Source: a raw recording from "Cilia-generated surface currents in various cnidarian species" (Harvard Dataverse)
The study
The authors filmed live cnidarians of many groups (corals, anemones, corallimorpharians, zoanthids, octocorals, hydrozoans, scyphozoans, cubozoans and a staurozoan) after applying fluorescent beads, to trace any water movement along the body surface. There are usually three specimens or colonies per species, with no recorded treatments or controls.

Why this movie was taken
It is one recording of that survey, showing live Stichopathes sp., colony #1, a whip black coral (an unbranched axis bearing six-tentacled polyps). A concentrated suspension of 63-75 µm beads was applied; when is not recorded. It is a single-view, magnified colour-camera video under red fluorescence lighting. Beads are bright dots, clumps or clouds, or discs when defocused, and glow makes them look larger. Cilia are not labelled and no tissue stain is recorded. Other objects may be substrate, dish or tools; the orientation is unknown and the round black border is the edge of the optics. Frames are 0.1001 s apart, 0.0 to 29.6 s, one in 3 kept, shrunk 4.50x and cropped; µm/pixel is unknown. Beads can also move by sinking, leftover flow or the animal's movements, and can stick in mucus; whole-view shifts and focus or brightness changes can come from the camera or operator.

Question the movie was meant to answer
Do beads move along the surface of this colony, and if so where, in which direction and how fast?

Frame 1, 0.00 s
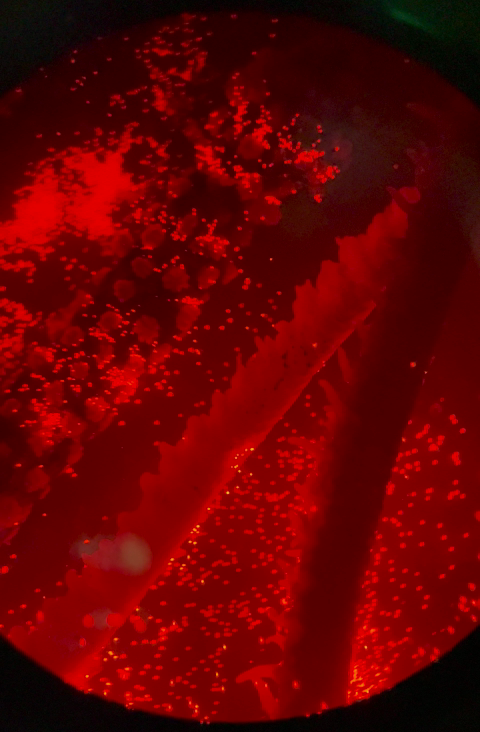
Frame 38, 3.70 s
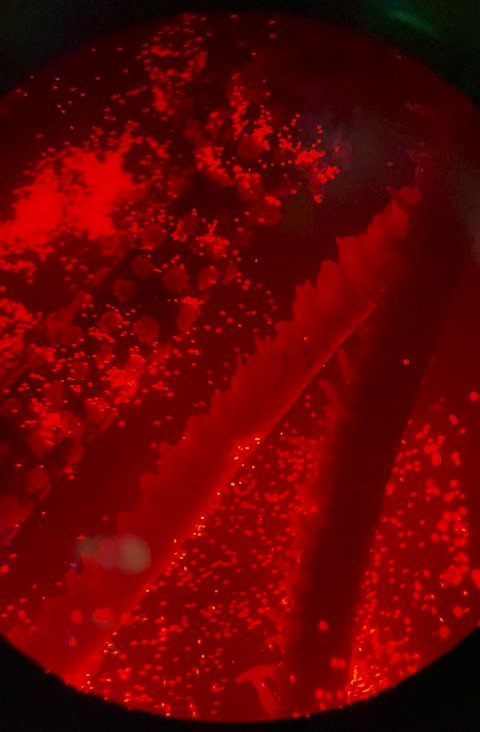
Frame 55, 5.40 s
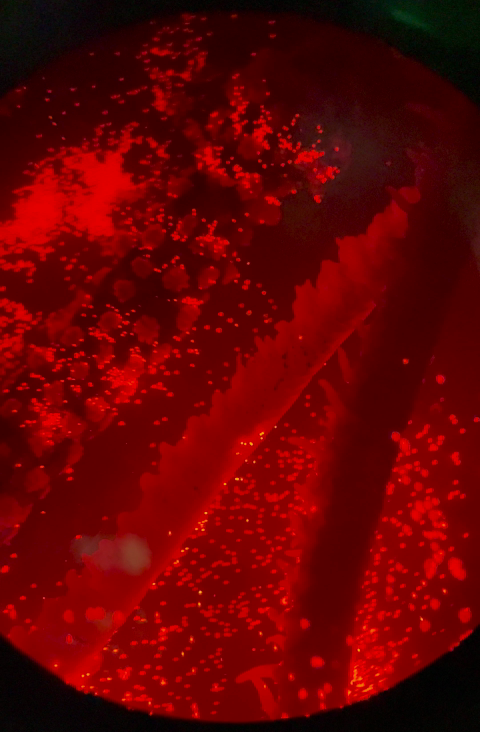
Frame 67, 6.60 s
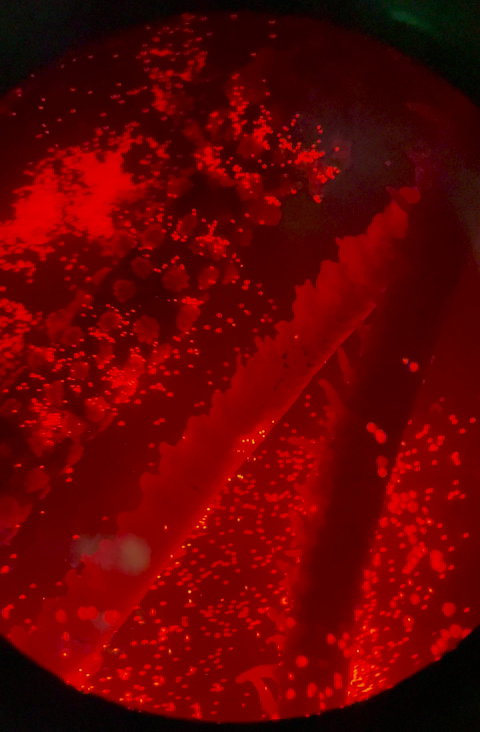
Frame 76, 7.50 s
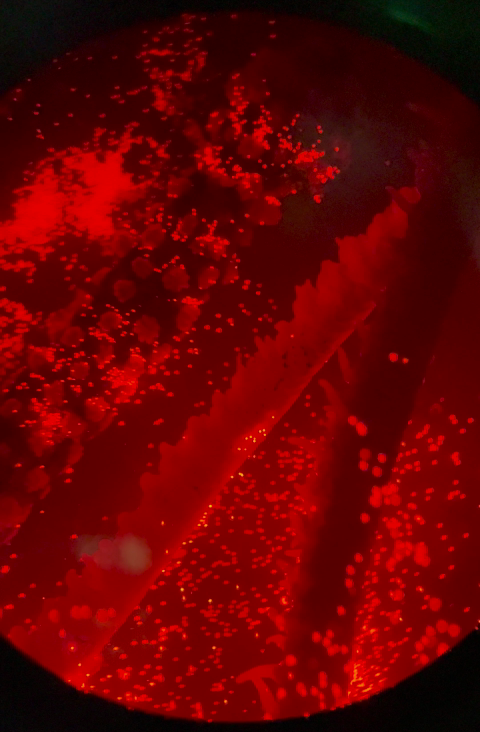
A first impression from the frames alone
Edge creep keeps its pace while the open-water drift appears to strengthen. In the sheets, the cluster on the band advances toward the junction by similar small steps from start to end. Drift over the lower axis looks roughly twice as fast at 16.7-18.6 s as at 2.5-6.6 s. A return eddy powered by the drift should speed up with it. A creep that does not follow the drift would favour a motor belonging to the band, such as cilia or a moving mucus sheet if the band is tissue. The displacements were read by eye from reduced frames, and eddy strength at the band was not measured, so this is suggestive only.

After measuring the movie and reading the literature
Whip coral edge beads slow while drift quickens
Beads on the smooth, polyp-free edge of one whip black coral creep along it against the passing water (45 of 46 tracks), but contrary to the first reading they slow about fourfold over 30 seconds, and such along-the-stalk transport is already published.

The pale band is a stretch of whip coral with polyps on its scalloped side and a bare, smooth opposite edge. The first reader saw beads creep along that edge at a steady pace while the open-water drift doubled, and took the steadiness as a sign that the band has its own motor.

The steadiness is wrong. Across five successive six-second windows, unselected edge beads have median speeds of 2.6, 1.9, 1.6, 1.1 and 0.6 px/s, and the decline holds within fixed stretches of edge. It is not universal: 20 of 29 long tracks slow and 9 do not. Ten beads sampled both early and late give a non-significant paired test. Beads that last were not slower at first than beads that are lost, so survivorship is not the main cause, but late tracks start slowly.

The creep itself is real. The camera is steady, and 45 of 46 edge tracks go up-band. They move against the down-band component of the passing drift.

The drift does quicken, though less cleanly than stated. Discs over the lower dark axis rise from about 10 to about 20 px/s in fine bins, and single discs accelerate. In the reader's own windows doubling is absent, because the late discs are few and small. Bead height cannot be read from a single projection, so part of the rise may be sampling.

Creep and drift therefore do not rise together. Their negative correlation (-0.82 over all discs, not significant over the axis alone) is two opposite trends and does not show that one sets the other. The better argument for a motor on the band is spatial: speed is highest just inside the edge, and 10 of 12 tracks beyond it go the other way. Three tracks on the band face last to the end at about 5 px/s. That evidence is thin outside the edge.

Three other movies also show along-axis creep (89 of 106, 72 of 103 and 107 of 180 tracks). There, off-axis beads mostly move in the same general direction, so they repeat the creep without testing its independence. Slowing repeats in one of three.

The transport is known. The source paper reports Stichopathes currents along the main stalk. PMC13319206 reports flow toward the tip on the polyp-free side, images the cilia and verifies their inhibition. A dead whip, inert rod or ciliary block would be needed here and does not exist, so the motor remains inferred. Only the local slowing is unreported in what I read, and it may be ordinary sticking or crowding.

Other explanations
1. Return eddy driven by the drift (about 12%). For: no inert control; a three-dimensional recirculation between two stretches of whip is possible. Against: creep falls as drift rises; speed highest at or inside the edge.
2. Leftover application flow or sinking as sole cause of creep (about 6%). For: creep decays; application time unknown; in the other movies off-axis beads move roughly the same way. Against: here 45 of 46 oppose the drift.
3. Slowing caused by opposing drift (about 20%). For: opposite trends. Against: right of the axis the drift fades late and creep does not recover.
4. Slowing is survivorship (about 20% as a substantial contributor). For: paired p=0.16. Against: beads lasting past frame 200 were not slower early (2.85, n=10) than those lost (2.48, n=13), and 20 of 29 tracks slow.
5. Re-found beads and late arrivals starting slow (about 30% as a contributor): late tracks start at 0.74 px/s (n=10).
6. Drift rise is height or position sampling (about 40% as a contributor). For: speed differs with place and size. Against: single discs accelerate, size-matched discs rise.
7. Camera drift: excluded for the creep.

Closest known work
PMC13319206 (opened; nearest): Stichopathes sp. from the Canary Islands; 'strong upward flow' on the polyp-free side carrying particles toward the apical tips; near-surface mean 341 um/s; cilia imaged; inhibition by orthovanadate verified with PIV. Same side and kind of transport. Differs: small tracers. Left as new: only the slowing of edge beads while drift quickens, not found in the passages read and seen in one movie.
PMC13111671 (opened; source): same genus and dataset; along-stalk currents. Differs: no time course found in the passages read.
PMC7200650 (opened, passages): Porites cilia under several flow speeds, active and arrested. Differs: stony coral, vortices rather than bead creep.

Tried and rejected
Constant creep speed: rejected, with and without track selection. My first direction count (43) was circular; replaced by 45 of 46 unselected. Camera motion. Rigid raft. Doubling of drift in the reader's own windows: not found. Fast beads leaving as main cause of slowing: not supported. Slowing shared by all movies: 1 of 3. Other movies as a test of creep against drift: they do not discriminate.

